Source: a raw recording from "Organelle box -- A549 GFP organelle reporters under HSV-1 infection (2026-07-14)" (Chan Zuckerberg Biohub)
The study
Live A549 human lung adenocarcinoma cells, each well carrying one GFP-tagged organelle marker, are left uninfected or given mCherry-tagged herpes simplex virus 1 (HSV-1) at MOI 3 and imaged on a spinning-disk confocal. For this marker the archive holds 32 infected fields (wells C5, D5) and 18 uninfected fields (A5, B5).

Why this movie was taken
It is one infected field from a systematic collection, not chosen for what it shows. Four panels show the same field. Top left: GFP-tagged PNPLA2, a marker for lipid droplets, as a maximum projection that may not span the cells' whole depth. Top right: label-free phase, one plane. Bottom left: the virus's mCherry, which fills infected cells, one plane. Bottom right: Hoechst (DNA), one plane. There are six frames, at 0, 3, 6, 9, 12 and 15 h after virus was added; cells can move, divide or detach unseen between them. Scale 0.351 µm per pixel. Fluorescence is reduced in size and shown at fixed contrast with gamma 0.7; the brightest parts can saturate. Bleaching, drift and focus are not corrected.

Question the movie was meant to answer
Do the PNPLA2 signal, cell shape, nuclear DNA stain and viral mCherry signal change over 15 h after HSV-1 is added, and if so when and in which cells?

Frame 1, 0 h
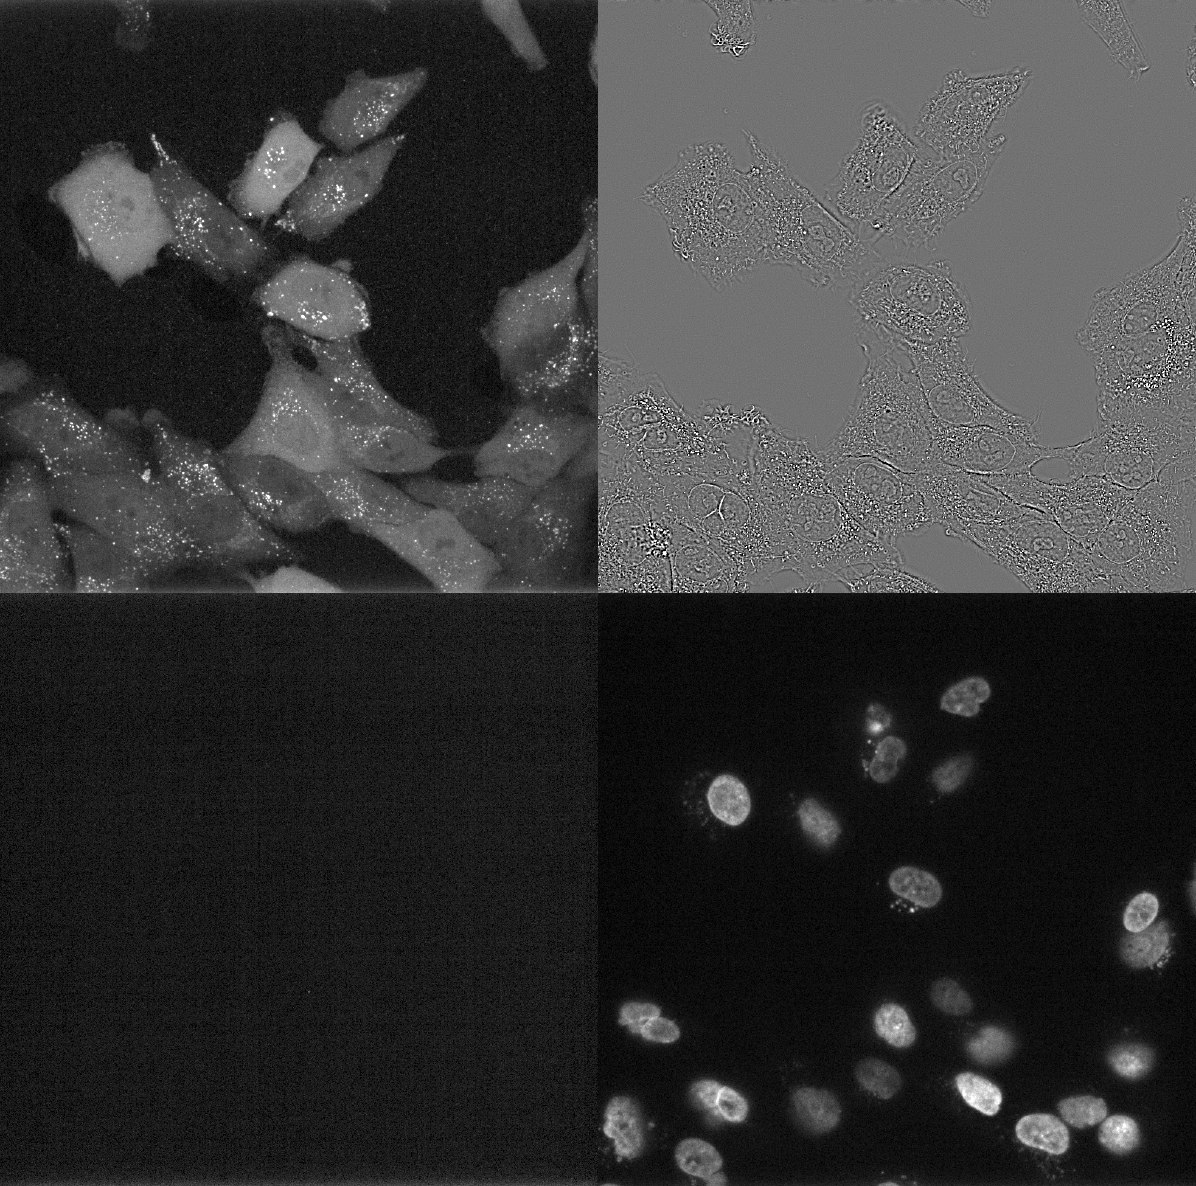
These A549 lung carcinoma cells store neutral lipid in droplets, and the tagged protein, PNPLA2 (ATGL), is the lipase that begins breaking down the triglyceride. It acts at the droplet surface but also has a soluble pool, so its signal reports where the enzyme is, not directly how much fat is stored. Here it marks bright puncta, often clustered beside the nucleus, over a diffuse cytoplasmic haze. The haze differs greatly between neighbours, probably from unequal expression of the tag; the brightest, broad cell at the edge of the group has only faint puncta.

HSV-1 is known to deliver its genome through nuclear pores, replicate in the nucleus and push host chromatin aside, often rounding the cell later. The experiment asks whether PNPLA2 changes as this proceeds, and in which cells.

For now the cells look uninfected: mCherry is at background everywhere, as expected before viral genes have been expressed, though virus particles could already be attached. The cells are flat and spread, with neighbours touching and nucleoli visible in phase. Most nuclei are smooth ovals with textured chromatin. One small, uneven nucleus with a bright clump in the upper group suggests a pre-existing abnormality. Hoechst specks beside several nuclei could be dye held in vesicles or extranuclear DNA.

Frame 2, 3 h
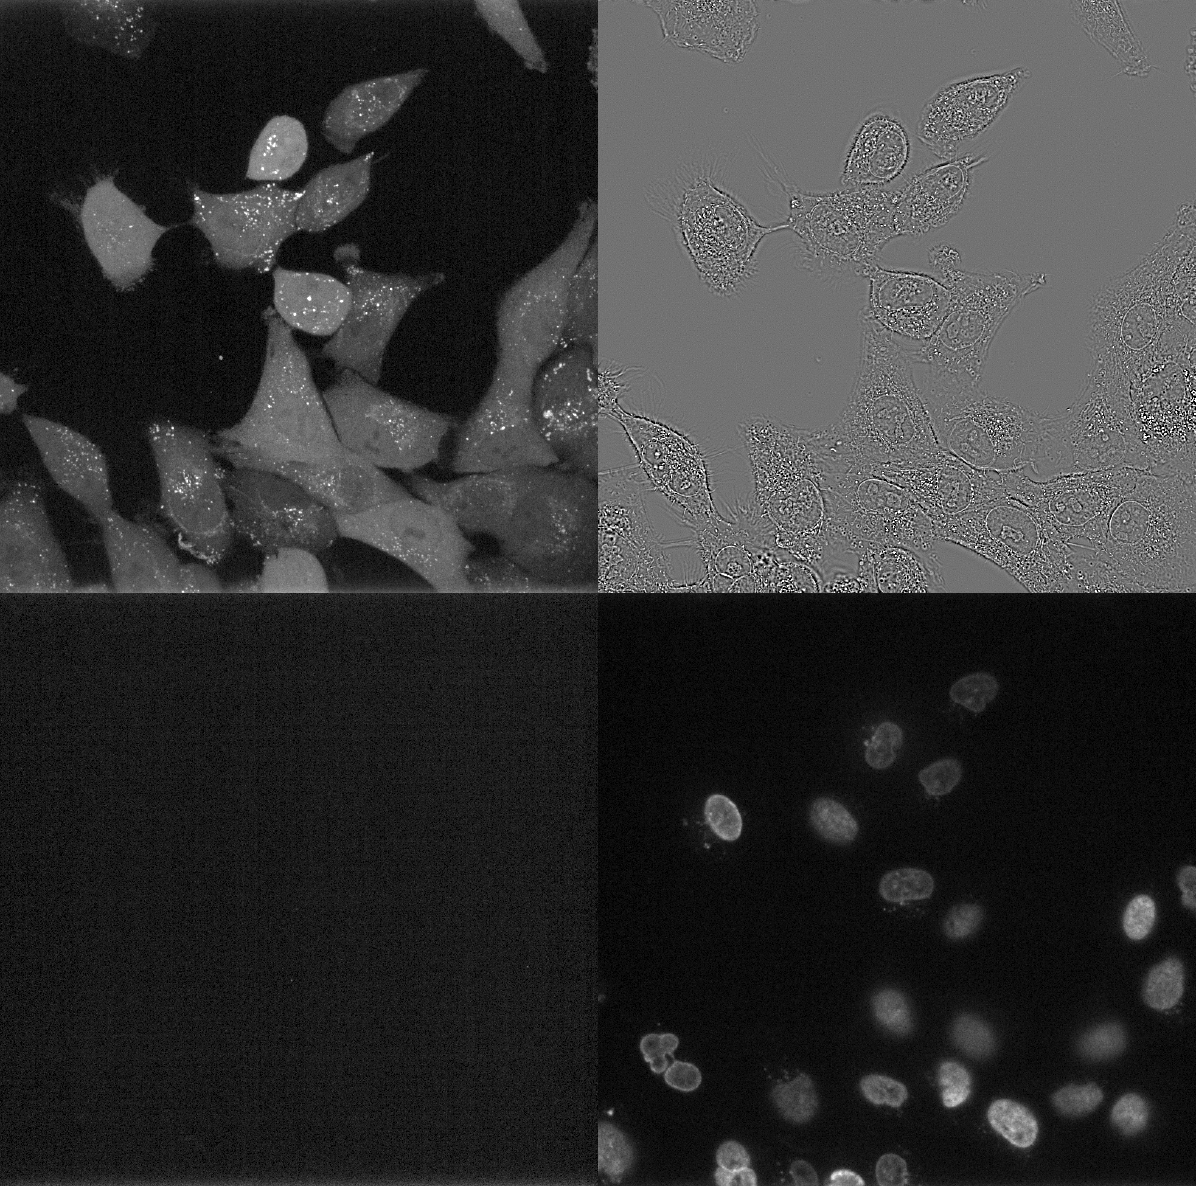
Many cells have pulled in their edges and lost contact with neighbours, before any viral mCherry is detectable. The broad, bright PNPLA2 cell has narrowed, leaving fine fibres, probably retraction fibres, where its margin had been and a thin tether to its neighbour. The bright cells in the upper group and at the centre are more compact and smooth-edged, and gaps have opened in the lower-left sheet. This suggests actomyosin contraction and weakened adhesion. Over the same interval cells in three uninfected fields spread further, covering 7 to 16% more area, whereas this field lost about 11% and two other infected fields 8 and 16%. The contraction therefore goes with exposure to virus rather than ordinary migration, although which viral or host response drives it, or whether the inoculum contributes, is not reported here.

mCherry at background does not exclude infection: viral genes may be active before enough reporter has accumulated and matured.

PNPLA2 still marks puncta in most cells. The compact central cell now has scattered spots, a few large, which could be fused, clustered or repositioned droplets. Most nuclei remain oval, without clear chromatin margination; dimmer Hoechst in some could be focus or bleaching. The small clumped nucleus is no longer distinct.

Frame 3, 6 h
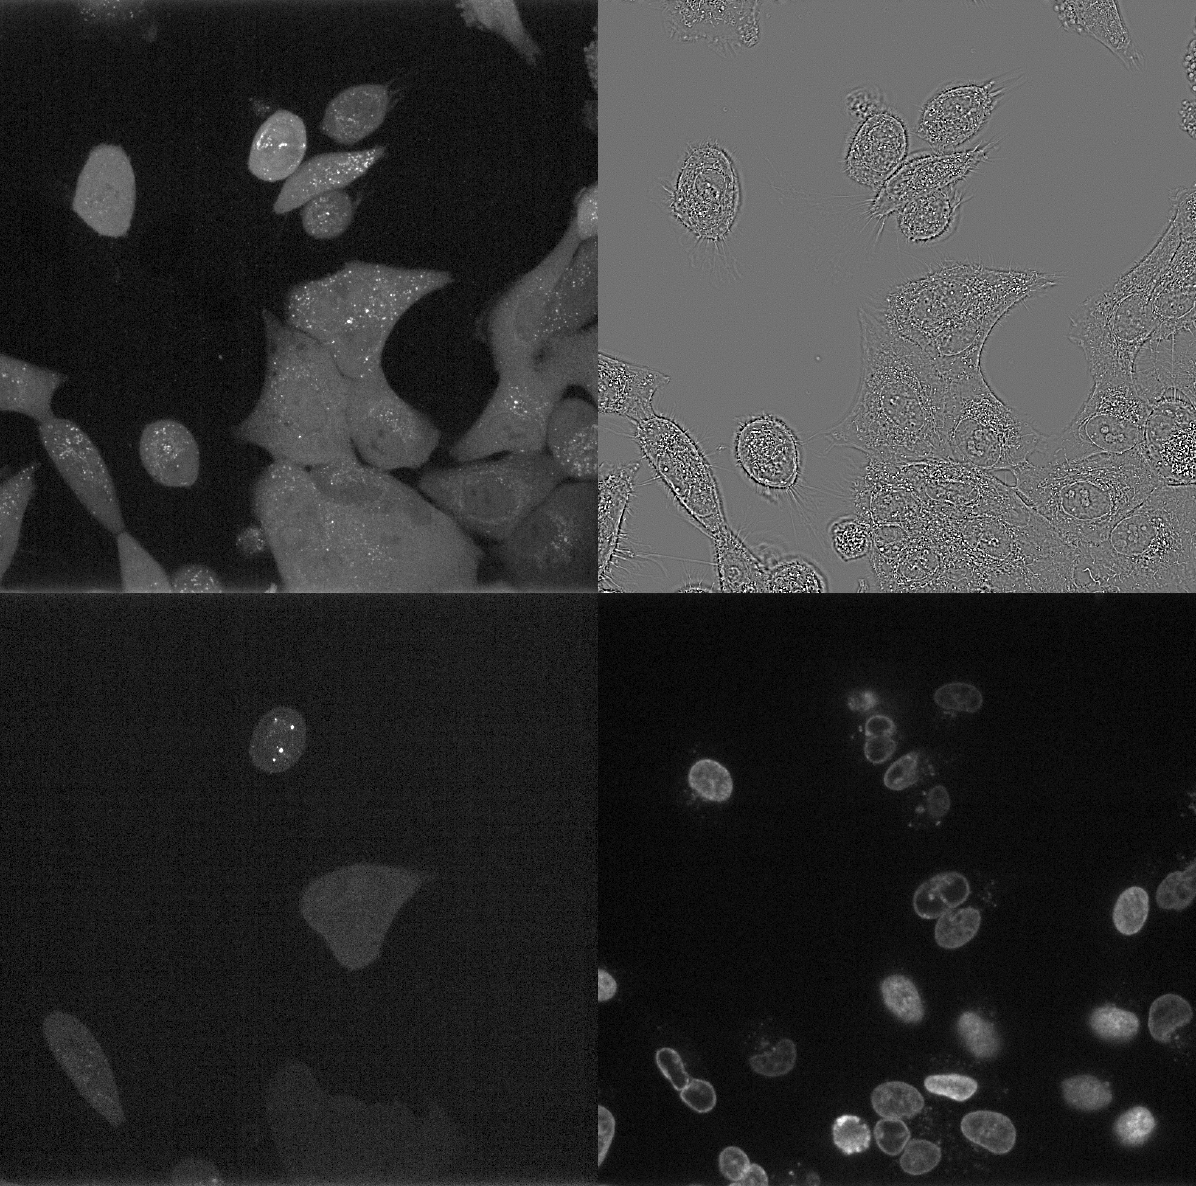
Viral gene expression is now detectable, and some infected cells appear to be fusing. The mCherry fills the central cell, which contains two nuclei with no boundary between them where two cells differing about twofold in PNPLA2 haze met at 3 h; the haze is now even at an intermediate level, as expected if their cytoplasms have mixed. Below it, several cells have become one broad, multinucleate mass, also with nearly uniform haze and with faint mCherry. The mCherry skirts a region along the mass's upper edge that holds its own bright, filled nucleus and has dimmer PNPLA2, probably a cell left out. HSV-1 gB, gD and gH/gL on the cell surface are known to drive such fusion; overlap or failed division fits less well.

The compact upper cell's two-lobed nucleus, one central nucleus and the paired nuclei of an elongated mCherry-positive cell at the left now have Hoechst rims around dark interiors, suggesting viral replication compartments pushing chromatin outward. That left cell already had paired nuclei at 0 h, so it is not evidence of fusion. The upper cell's mCherry also forms bright spots, perhaps protein aggregates or assembly sites.

The broad PNPLA2-bright cell has lost its tether and another has rounded, both without detectable mCherry; the latter's hollowed nucleus hints at infection below detection. PNPLA2 puncta persist, but are sparse and faint in the large mass, possibly through redistribution or droplet loss. A small round cell with clumped chromatin is probably dying.

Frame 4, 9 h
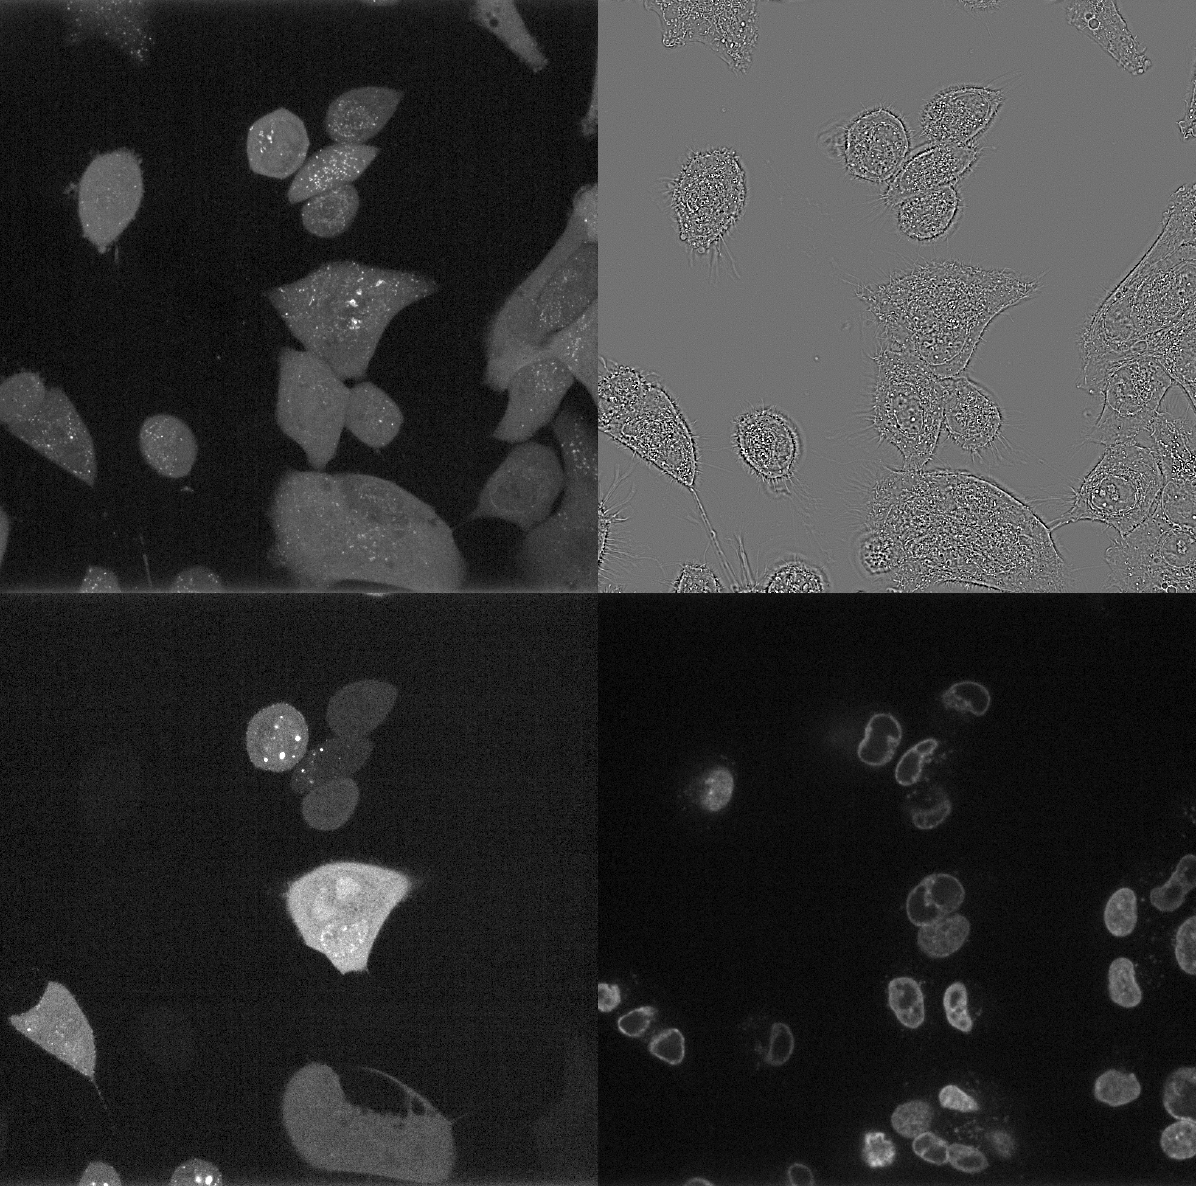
Viral expression is rising and spreading through the field, though cells are not in step. In the central binucleate cell, mCherry has surged about sixfold. Its upper nucleus carries smooth mCherry patches where Hoechst is excluded, probably replication compartments, while the lower has only fine spots and more evenly filled chromatin. Nuclei sharing cytoplasm are thus at different stages, fitting fusion of cells infected at different times. The rest of the upper group now has faint mCherry and marginated chromatin, and the spindle-shaped cell there has begun to form mCherry aggregates.

The broad PNPLA2-bright cell and the rounded cell to its lower right have also just crossed the detection limit, still compact, with mCherry barely above background. The rounded cell's nucleus is already clearly hollow. Onsets hours apart are expected: in Vero cells the start of HSV-1 reporter expression varied by more than 3 h at MOI 5 (PMC5671993).

The two cells between the central one and the large mass have contracted, and their nuclei are developing clearings with hardly any mCherry, so these changes can precede clear reporter signal. The right-hand sheet stays largely spread and mCherry-negative, apart from a faintly positive cell at its lower edge.

In the large mass mCherry has risen, but it still stops around the separate cell at its upper edge.

PNPLA2 forms larger clumps near the central cell's upper nucleus, suggesting droplets clustering or merging; puncta persist in most infected cells, so there is no general loss.

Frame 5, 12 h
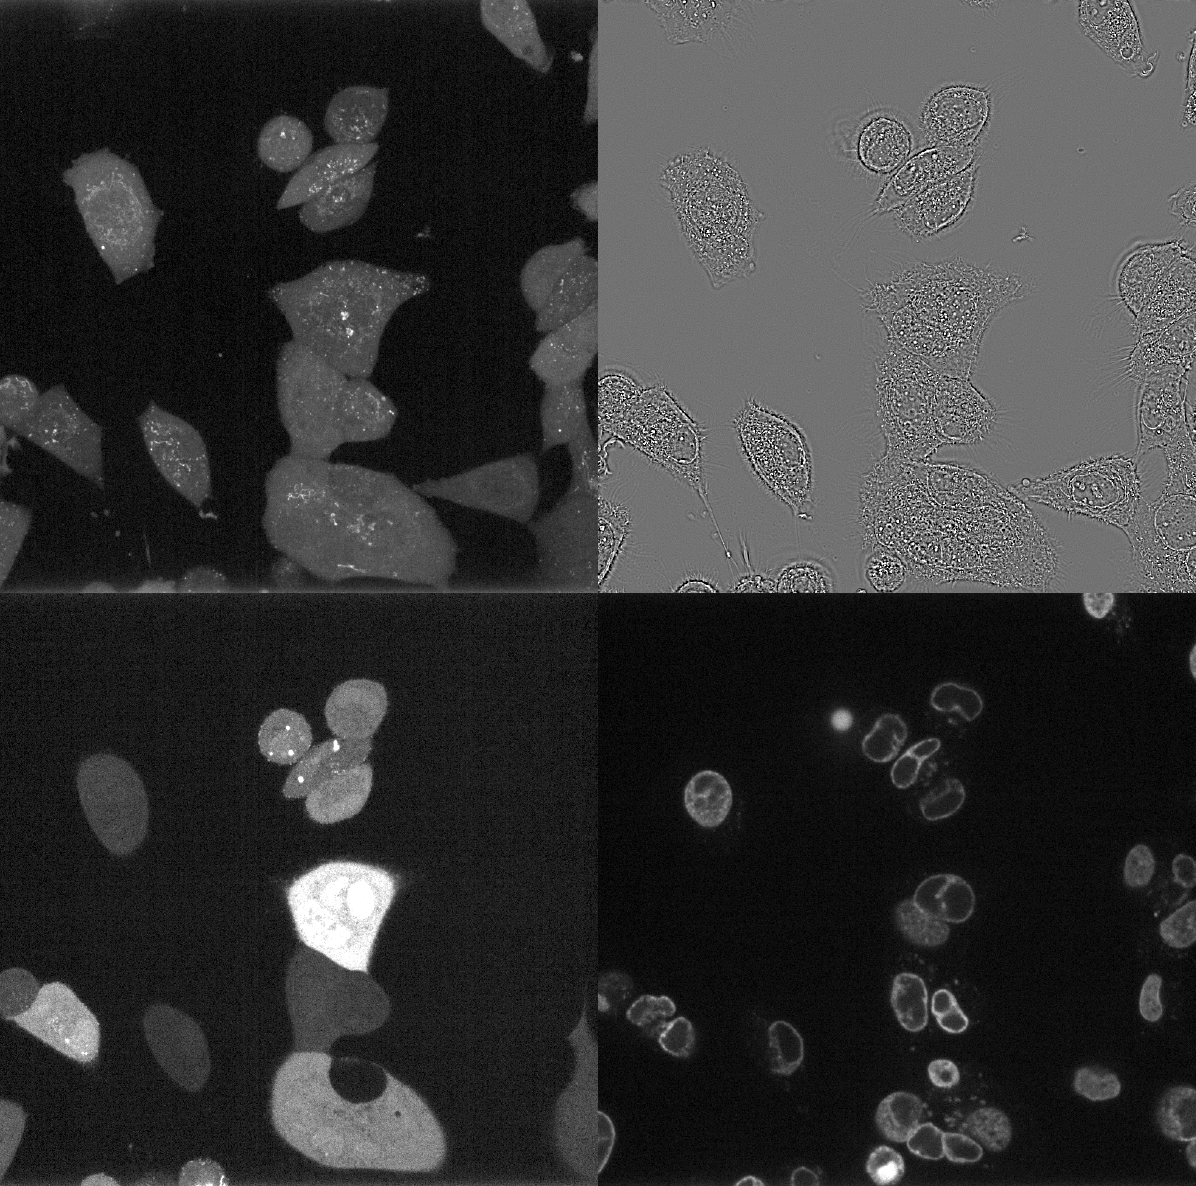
Infection is now visible in most of the field, and the affected cells are not simply rounding up on the way to death. The formerly PNPLA2-bright cell and the rounded cell to its lower right, barely mCherry-positive while compact at 9 h, have spread or elongated again as their mCherry climbs six- to eightfold; the first covers nearly half as much area again. Their earlier contraction was therefore reversible. In the first, the nucleus has enlarged and its chromatin has clearings, probably growing replication compartments.

The central binucleate cell's mCherry is now close to saturation. The two cells below it share a similar faint mCherry level, which could reflect fusion or simply similar timing; phase still shows an outline around the smaller one. Sharp steps against the cells above and below argue against fusion there. The mCherry-free oval in the large mass still holds its own nucleus, supporting a separate cell.

PNPLA2 is no longer only punctate. It forms a fine net around the nucleus of the re-spread PNPLA2-bright cell, curved strands in its elongated neighbour, and clumps with a few strands in the large mass. Two other infected fields show similar threads at this time, while uninfected cells have mainly dots over a faint perinuclear haze. The threads could be droplets strung in rows or enzyme moved onto membranes such as endoplasmic reticulum, so they need not mean more fat. The rounded upper cell shows fewer puncta.

A body with dense, featureless DNA beside that cell has come into the plane, probably a dead cell's remains. The right-hand sheet has retracted, mostly without detectable mCherry.

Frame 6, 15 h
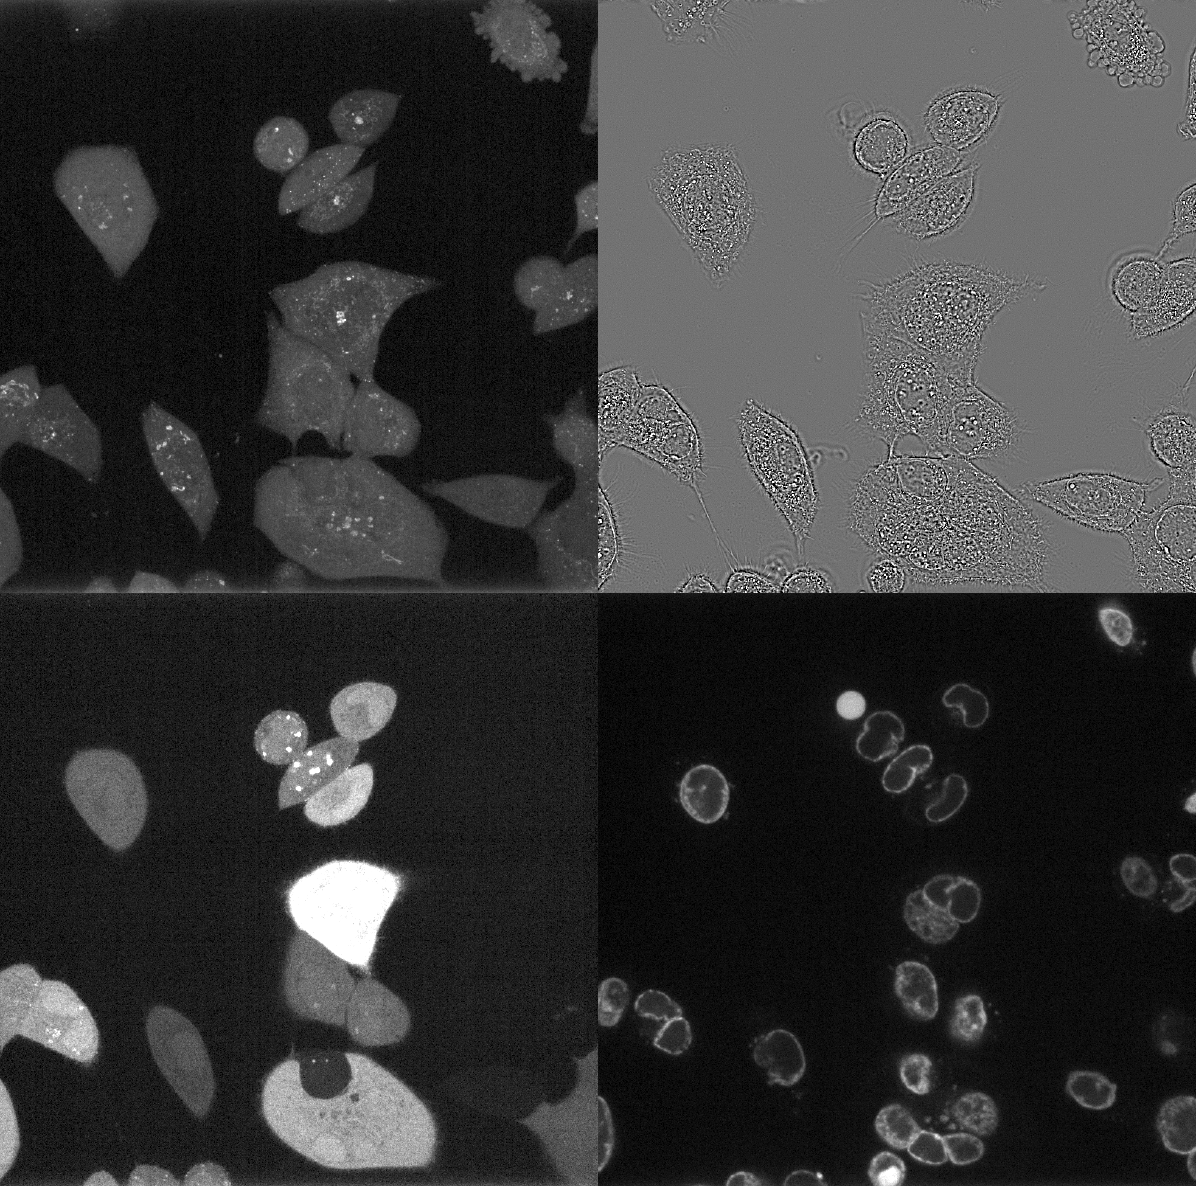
By 15 h, infected nuclei are being hollowed out, mostly without cell lysis. Chromatin in the formerly PNPLA2-bright cell has gone from patchy to a thin rim around a larger nucleus, as expected from expanding replication compartments, while its mCherry more than doubles. Across this and two other infected fields about 60% of measurable nuclei now have dark centres, against 5% or fewer in three uninfected fields. The central cell's lower nucleus still has filled chromatin, so shared cytoplasm has not synchronised the two.

A thin dark boundary separates the two cells below the central one, so their matched mCherry reflects similar timing rather than fusion. At the left edge, a dim rounded cell has more than doubled its mCherry to about two thirds of its neighbour's, but a step remains between them, so a rise in its own expression fits better than fusion. The oval in the large mass has become mCherry-positive, with two bright spots and a hollowed nucleus, suggesting later infection. One spindle-shaped cell of the right-hand sheet is now faintly positive, with a chromatin rim.

mCherry aggregates have multiplied in two upper cells. The nets and strands of PNPLA2 have largely given way to fewer, coarser bodies in the broad cell, and round bodies dominate in the large mass, one with a dark centre as if coating a droplet. This is consistent with droplets merging, clustering or partial loss.

The cell at the upper right blebs violently without detectable mCherry, probably dying; infection below detection remains possible.

